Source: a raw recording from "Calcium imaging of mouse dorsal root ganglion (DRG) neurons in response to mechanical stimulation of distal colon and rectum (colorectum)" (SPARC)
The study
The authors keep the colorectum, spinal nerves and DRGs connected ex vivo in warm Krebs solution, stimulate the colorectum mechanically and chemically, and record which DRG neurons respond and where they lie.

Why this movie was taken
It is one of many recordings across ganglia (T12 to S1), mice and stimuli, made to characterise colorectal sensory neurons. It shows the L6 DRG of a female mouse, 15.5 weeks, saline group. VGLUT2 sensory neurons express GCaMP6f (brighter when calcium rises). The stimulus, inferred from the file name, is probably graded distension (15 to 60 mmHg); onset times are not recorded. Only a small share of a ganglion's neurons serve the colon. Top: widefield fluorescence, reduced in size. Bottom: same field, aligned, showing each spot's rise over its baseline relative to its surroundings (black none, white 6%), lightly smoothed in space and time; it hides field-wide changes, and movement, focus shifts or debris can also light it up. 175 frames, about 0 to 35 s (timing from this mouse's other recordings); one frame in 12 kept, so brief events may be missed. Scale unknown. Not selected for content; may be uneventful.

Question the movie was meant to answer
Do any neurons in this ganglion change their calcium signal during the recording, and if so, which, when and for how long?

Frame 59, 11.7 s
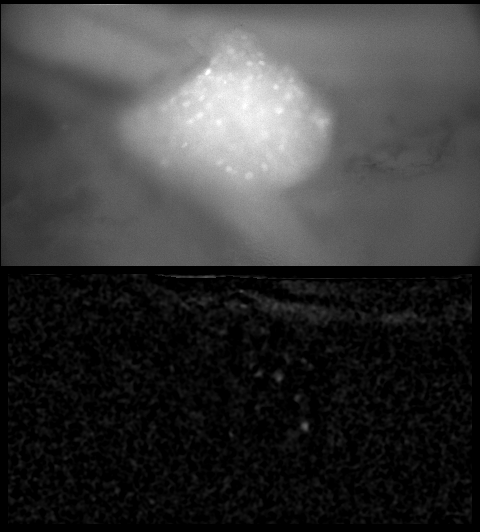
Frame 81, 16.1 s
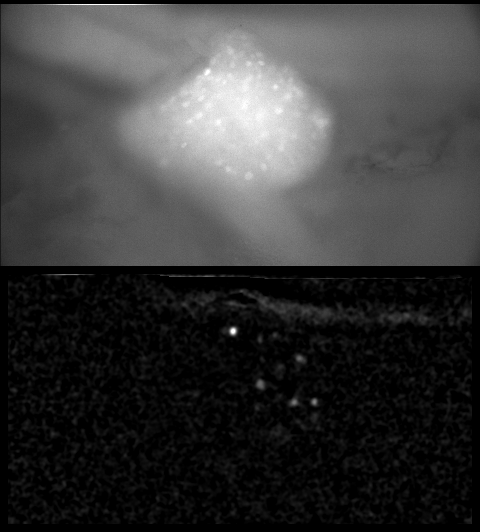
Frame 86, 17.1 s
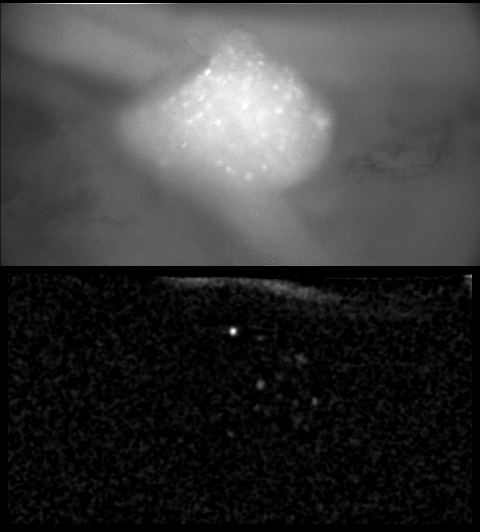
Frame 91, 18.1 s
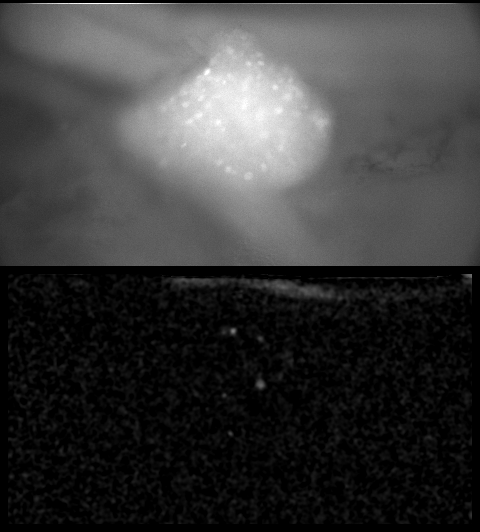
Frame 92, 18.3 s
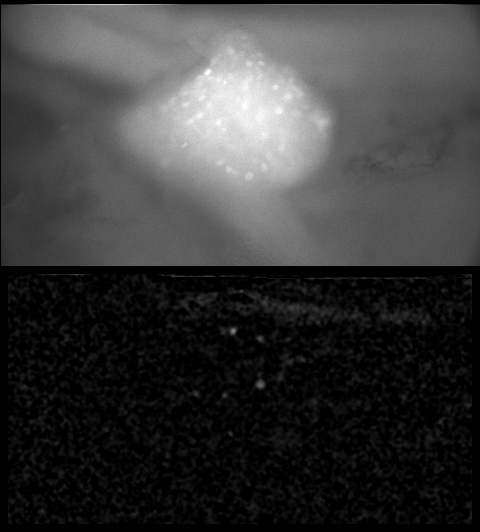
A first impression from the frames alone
Two probable colorectal afferents rank the same stretch series differently: one peaks at step two, the other grows to step four. Seen: both are silent in the first hold although the ganglion moves then too. The tip soma reaches about 8% or more in hold two, but only about 7%, with sags and bursts, in holds three and four. The outer flank soma ramps over about 3 s in each of holds two to four, to about 4, 5 and 7%. Displacement mostly grows, so one displacement artefact cannot easily produce a falling and a rising order together. Known: colorectal afferents differ in threshold and adaptation, and GCaMP sums spikes arriving within 1-2 s. Inference: one afferent fatigues or adapts after its first strong recruitment while the other codes rising pressure tonically. The notes give both time courses but do not develop the non-monotonic ranking of the tip cell across steps.

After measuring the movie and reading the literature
Erratic gut sensor's falling ranking does not repeat
One nerve cell that looked as if it answered a medium gut stretch best favoured that step in only one of three recordings and fired irregularly, while a second cell had its largest average answer to the last, probably strongest stretch in all three.

First, what failed. The tip cell's peak at step two appears in 1 of 3 distension recordings, and even there the fall from step two to step four has an interval including zero. The test that would separate pressure from history, random pressures with logged timing, cannot be run on this dataset, where sweep order is unknown.

What is seen is still real. In this movie the tip soma is silent in the first hold, then averages 7.3, 5.3 and 5.6%; the outer flank soma climbs 3.4, 4.5, 6.4%. Movement does not make this: the ganglion has shifted by hold one, 77 control spots stay flat, and a nearby responding neuron is flat across steps.

The same sites were followed in two more distension recordings. The outer cell has its largest mean in step four in 3 of 3. A neighbour five pixels away contaminates it, so I separated the two sources: it still rises from step two to three in 3 of 3, but from three to four securely in only 2 of 3. It may therefore plateau. The tip cell instead has step two as its weakest effective step in both repeats.

The tip fluctuates more than all but one of 256 control measurements over the three movies, and about twice as much as the outer cell. In the main movie this is unrelated to residual shift or to the other two cells. In one repeat it correlates 0.33 with sideways shift, so a little of that scatter may be movement. The bursts continue through release of step four.

The simplest account is therefore a neuron recruited at step two that then fires irregularly, one burst train happening to be large. Fatigue as a fixed property is not supported; depression after one unusually strong response remains possible at about 12%. Spiking, colonic identity, pressures and the cause of bursts are inferred. Gut-wall contraction could drive them, but was not recorded.

Processing matters here. Keeping one frame in twelve may miss brief events and lower peaks, but odd and even frames give the same tip ranking. The lower panel clips at 6% and cannot show it, so I used the upper panel. Widefield blur mixes neighbours, as at the outer pair.

Neither cell responds clearly to shear where readable (outer 3 of 3, tip 2 of 3). With nominal pressures both fit the high-threshold muscular class of PMC6513768 and PMC7991386. The former cautions that transient size is unreliable between neurons. What remains is a small lead from two cells in one mouse: afferents with one apparent threshold may differ in reliability.

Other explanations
1) Tip afferent fatigues or adapts after first strong recruitment (first reader). For: step 2 largest in the main movie. Against: in the two repeats step 2 is the smallest of steps 2-4 (h2-h3 intervals -2.91 to -0.79 and -2.94 to -0.89), and in all three it grows within step 2. As a fixed property: about 5%. As depression only after an unusually strong step 2: about 12%; the test (known sweep order, intervals, random pressures) cannot be run here.
2) Movement or focus artefact making the main ranking. Against: silent step 1 despite movement, flat controls, constant profile, shift correlations in the main movie -0.06 and 0.02. 2%. Small contribution to tip scatter in the first repeat not excluded.
3) Local gut-wall contractions drive the bursts. For: bursts continue at and after release. Against: not shared with outer or inner cell. No wall recording. 20-30%, compatible with the best explanation.
4) Calcium signal ceiling in the tip. Against: it reached 10.4% in step 2, then less. Under 5%.
5) Outer rise caused by a neighbour about 5 px away. The neighbour is real and grows most in step 4 in the main movie (unmixed 1.0, 0.9, 2.8, 10.5 grey levels). After unmixing, the outer cell still rises: 7.4, 10.8, 14.2; 6.0, 9.6, 11.5; 3.8, 12.3, 14.2 in steps 2-4 of the three movies. It does not create the order, but in the second repeat the two sources have nearly identical courses and separation is weak.

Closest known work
PMC6513768 (Guo 2019, same group; opened), nearest: same preparation, same four 5 s steps, high-threshold muscular neurons in L6. It warns that transient magnitude differs between neurons and prefers transient counts. Differs: passages read do not rank one cell's amplitudes over steps or repeat sweeps. What is left: one cell with an unstable ranking beside one with a stable peak step, in one ganglion.
PMC7991386 (Bian 2021; opened): same method and classes; distension firing usually too fast to resolve single spikes.
PMC13254814 (bladder preprint; passages opened): afferents rising linearly or plateauing with pressure; other organ, electrical recording.
PMC3791392 (stretch-activated endings in mouse colon; not opened, search result).

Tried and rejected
Movement/focus (shift, control spots, spot profile, shift correlation). Display clipping and calcium ceiling. Fixed tuning to step two (0 of 2 repeats). Spillover as sole cause of the outer rise (two-source unmixing). Frame choice (odd/even frames agree). Measurements against my reading: outer step 4 over step 3 not secure in the second repeat; tip correlates 0.33 with x shift in the first repeat; burst contrast shrinks with the smallest ROI (2.1-2.7 against 1.2-1.8); one shear movie unreadable for the tip. Not pursued: a bright sustained spot (y159, x223) seen in the main movie only of the three distension movies. The first registration script failed and was replaced. Literature searches in checks showed no paper on sweep-to-sweep ranking in titles and openings; weak evidence of absence.

